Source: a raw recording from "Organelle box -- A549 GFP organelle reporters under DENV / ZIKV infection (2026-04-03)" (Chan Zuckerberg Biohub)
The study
Live A549 human lung adenocarcinoma cells, each well carrying one GFP-tagged organelle marker, were imaged in 3D every 6 h on a spinning-disk confocal, either uninfected (two wells) or infected with dengue or Zika virus.

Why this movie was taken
It is one of 9 fields of the Zika well (D3) for the PNPLA2 marker, in a collection that allows organelles to be compared across conditions; dengue (C3) and uninfected (A3, B3) wells were filmed with the same marker and are shown at the same fixed contrast. Nobody chose this field for what it shows. Left panel: GFP-tagged PNPLA2, a marker for lipid droplets, as a maximum projection that may not span the whole cell depth (gamma 0.7; the brightest parts can saturate). Right panel: label-free phase of the same field, one plane, reconstructed from brightfield. Four frames, at 0, 6, 12 and 18 h after the first; filming began a few hours after virus was added, dose not given. 0.352 µm per pixel. No channel reports which cells are infected. Cells can move, divide or detach between frames; bleaching, drift and focus are uncorrected. Fields of one well may overlap and are not independent replicates.

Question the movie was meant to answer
Do the PNPLA2-GFP signal and the cells' shape, number or arrangement change over 18 h in the Zika-infected well, and if so, how?

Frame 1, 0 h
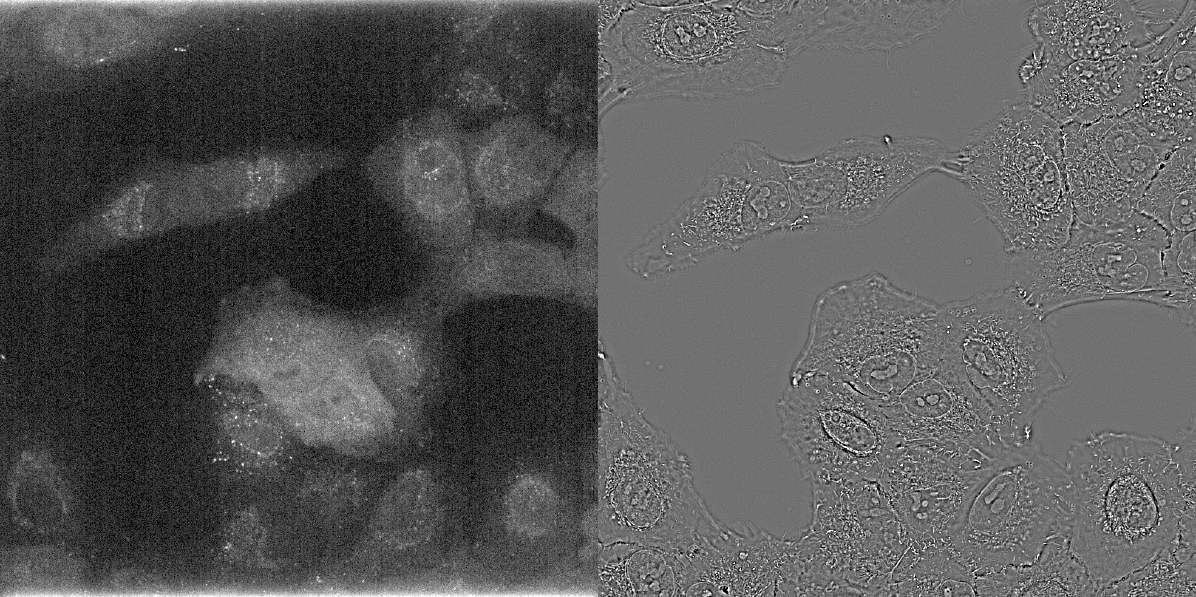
These A549 cells are lung epithelial tumour cells that store spare fatty acids as triglyceride in lipid droplets. PNPLA2 (ATGL) is the lipase that starts breaking that store down: it moves between cytosol, ER and droplet surface, so its GFP tag reports where the enzyme sits, not how much fat is stored or how active the enzyme is. Zika replicates on ER membranes, and in other work flaviviruses bind capsid to droplets and draw on their lipid; the experiment probes whether that shifts PNPLA2 or harms the cells.

A few hours after virus addition, most PNPLA2 appears as a dim haze with small puncta, probably enzyme on droplets. Expression varies: two adjoining cells in the central island are filled with diffuse PNPLA2, their nucleoli standing out dark, while a neighbour has little haze but crisp puncta. In an elongated pair, puncta cluster on the far side of each of two neighbouring nuclei, perhaps because these are recently divided daughters.

The cells are flat and spread in islands with open substrate between them, with clear nuclei and nucleoli and no widespread rounding or detachment. Infection may already be under way, since early replication need not change shape, and nothing here shows which cells carry virus.

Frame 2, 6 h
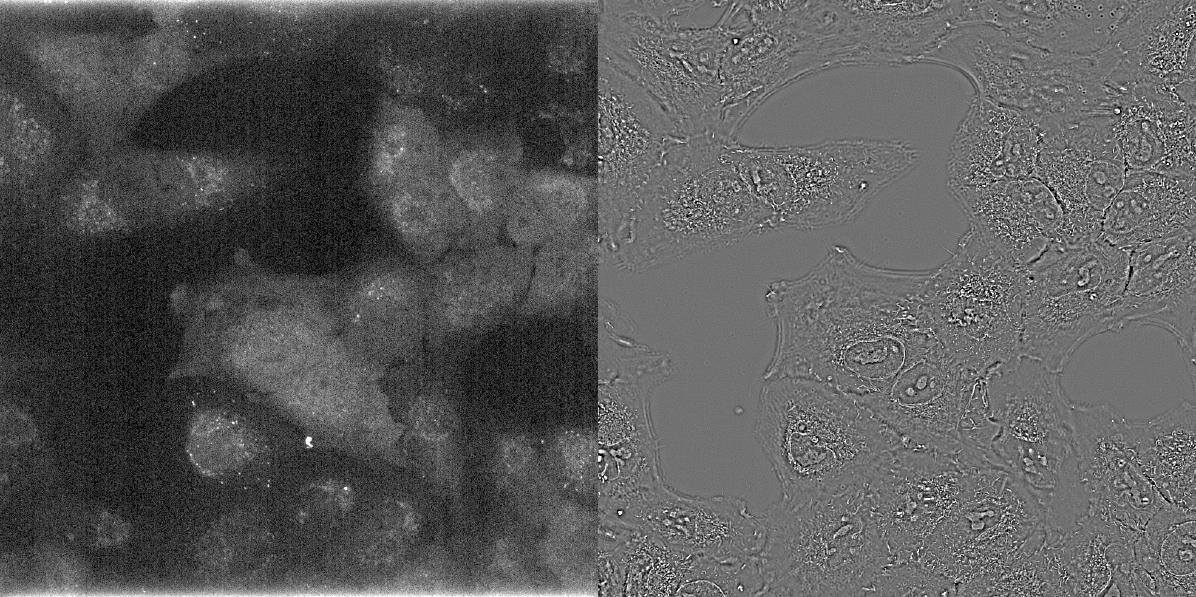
The cells are behaving like a healthy, motile epithelium: over 6 h they spread into open substrate and their islands merge. The central island now joins its right-hand neighbours broadly, and cells arching across the top enclose a smooth-edged gap. The elongated pair has lost its thin tether to the right-hand island, broadened and met cells on its other side. Where one large cell bordered that island, two similar ones now lie together, probably daughters of a division between frames, though migration could also explain this.

PNPLA2 keeps its cell-to-cell pattern. The two diffuse-rich cells remain brightest, though somewhat dimmer as they spread, which thinning, bleaching or focus could explain. Their neighbour's scattered puncta now lie mostly around its nucleus, and the pair's clusters persist, so droplet-associated enzyme is still present. One compact, saturated spot is new, possibly an aggregate or debris. No widespread rounding or loss suggests viral damage, but this does not exclude early infection.

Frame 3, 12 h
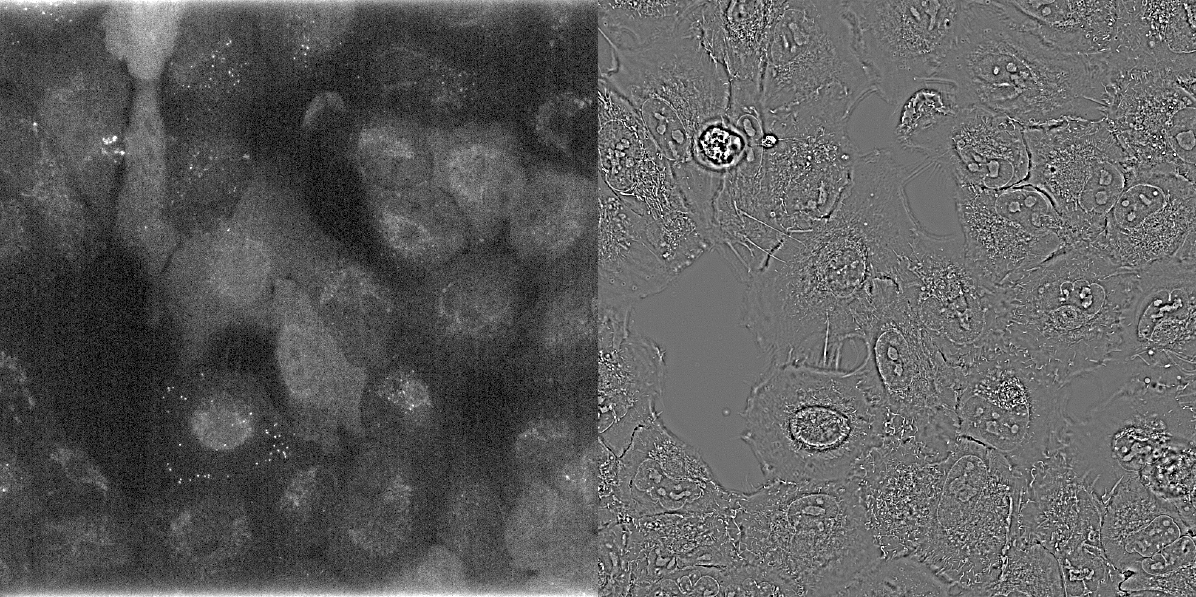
The cells keep migrating, now enough to change neighbours, and cover most of the open substrate. The two diffuse-rich cells draw apart until little more than a tip of contact remains, their nuclei moving from about 19 to 34 µm apart: the upper one moves into the large gap, which shrinks to small remnants, and the lower one narrows. A PNPLA2-rich cell and a dimmer, stretched one in line with it reach in from the top, so bright cells arriving here reflect movement as well as expression.

PNPLA2 redistributes in individual cells. Below the island, many of the punctate cell's spots now lie out in its thin margin. The haze over its centre was already there at 6 h and now matches a sharply outlined, grainy oval about 22 by 16 µm, probably the thick, domed cell body over the nucleus rather than the nucleus itself; uninfected cells can look alike. To its right, a cell gains brighter puncta over packed granules already visible at 6 h, probably droplets carrying enzyme.

A rounded, refractile cell with saturated clumps and a small bleb is probably dying. At the right edge two adjoining cells have become compact and coarsely granular with little PNPLA2, possibly dying too, and another compact cell lies in the remaining gap. These could be viral damage or ordinary turnover; most cells stay spread. The saturated spot seen at 6 h is gone, favouring loose debris.

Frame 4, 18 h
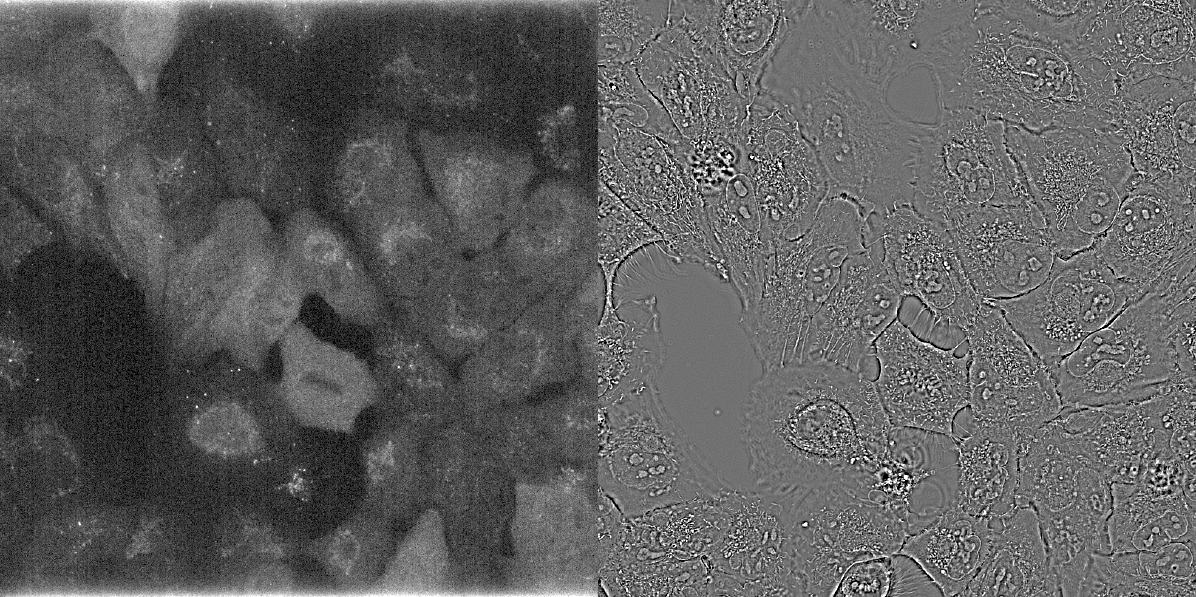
The lower diffuse-rich cell is probably dividing: it has drawn in its margins to a compact polygon, opening gaps on its borders, and PNPLA2 fills it except for a dark bar about 13 µm long and 3 to 4 µm thick, probably aligned metaphase chromosomes excluding the protein. Phase no longer shows its nuclear outline. It is only slightly brighter than at 12 h, which thickening as it contracts could explain.

The punctate cell below keeps its sharp outline, and a smoother, rounder nucleus now shows to one side inside it, with granular cytoplasm beside it. The outline therefore marks a domed cell body, with PNPLA2 haze filling it, and gives no sign of nuclear stress. Most of its scattered puncta are gone, and the tight group in the cell to its right has loosened; droplet use, enzyme relocation, retraction of the margin that held the spots, or focus could explain these.

The refractile dying cell has become a dark granular remnant without saturated PNPLA2, a smaller remnant lies where the two granular cells sat at the right edge, and a blebbed clump with bright PNPLA2, joined to the punctate cell by a strand, suggests another death beside a newly opened gap. The compact cell in the upper gap is gone, having spread, moved or detached. Elsewhere cells remain spread and largely confluent, with perinuclear PNPLA2. Thus 18 h brings scattered losses without widespread damage or a uniform PNPLA2 shift; this field alone cannot attribute them to Zika.

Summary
PNPLA2 (ATGL) starts triglyceride breakdown, and its GFP tag reports where the enzyme sits, on droplets or diffuse in cytosol and ER, rather than how much fat is stored or burned. At 0 h, flat A549 islands carry dim haze and small puncta, probably droplet-bound enzyme, with large cell-to-cell differences in level. By 6 h the cells spread and islands merge, while puncta stay mostly around nuclei. By 12 h the two diffuse-rich neighbours draw apart as cells close most of the large gap, and the punctate cell below them carries many spots in its thin margin around a domed, PNPLA2-hazy body. One cell rounds up, probably dying, and two at the right edge turn compact and coarsely granular. At 18 h the lower diffuse-rich cell is probably in metaphase, granular remains lie where the rounded and granular cells were, and a blebbed clump suggests a further death. The punctate cell has lost most scattered spots. Most cells remain spread, and open substrate has shrunk.

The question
The movie answers partly. Cell arrangement clearly changes: islands merge and cell cover rises from about 68% at 0 h to 83, 95 and 96%, through migration and spreading, probably with some division. Three uninfected fields also fill in (two measured 82 to 98% and 68 to 90%), so this is ordinary growth, not a Zika effect. Most cells stay flat, but about three probable deaths appear at 12 and 18 h. Similar coarse granular remains appear in a second Zika field and a dengue field, whereas three uninfected fields show at most one ambiguous clump; this hints at virus-linked death, but with one infected well per virus, few fields and no infection marker it is not shown. Limited damage would fit other work, where Zika's effect on A549 layers was clearest about 3 days after infection (PMC9431523). PNPLA2 changes locally, most clearly as puncta move outward and are then mostly lost in one cell, without a consistent field-wide shift: bright puncta hardly change in number here and fall in two measured uninfected fields. Dim signal, six-hour gaps, and uncorrected bleaching and focus could hide modest changes.

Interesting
The probable deaths cluster at 12 and 18 h, and the comparison fields lean toward infected wells. Late viral killing would explain this; so would chance or a difference between wells, and confidence is low. A caspase reporter with viral NS3 or envelope staining, scored over all fields and replicate wells, would separate these.

The punctate cell's spots spread outward by 12 h and mostly vanish by 18 h, as a granular clump appears beside it. It may be consuming droplets, releasing PNPLA2 from them, or losing the margin that held them; confidence is low because focus could contribute. A neutral-lipid dye imaged every few minutes, with and without the human-specific inhibitor NG497 (PMC12119457), would test this.

The probable metaphase cell stays polygonal and attached to neighbours at 18 h, whereas a dengue-well cell with a similar PNPLA2-free bar is round. Incomplete mitotic rounding is possible, but it may have been caught before rounding fully; confidence is moderate. Faster imaging with labelled histone, in infected and uninfected wells, would tell.

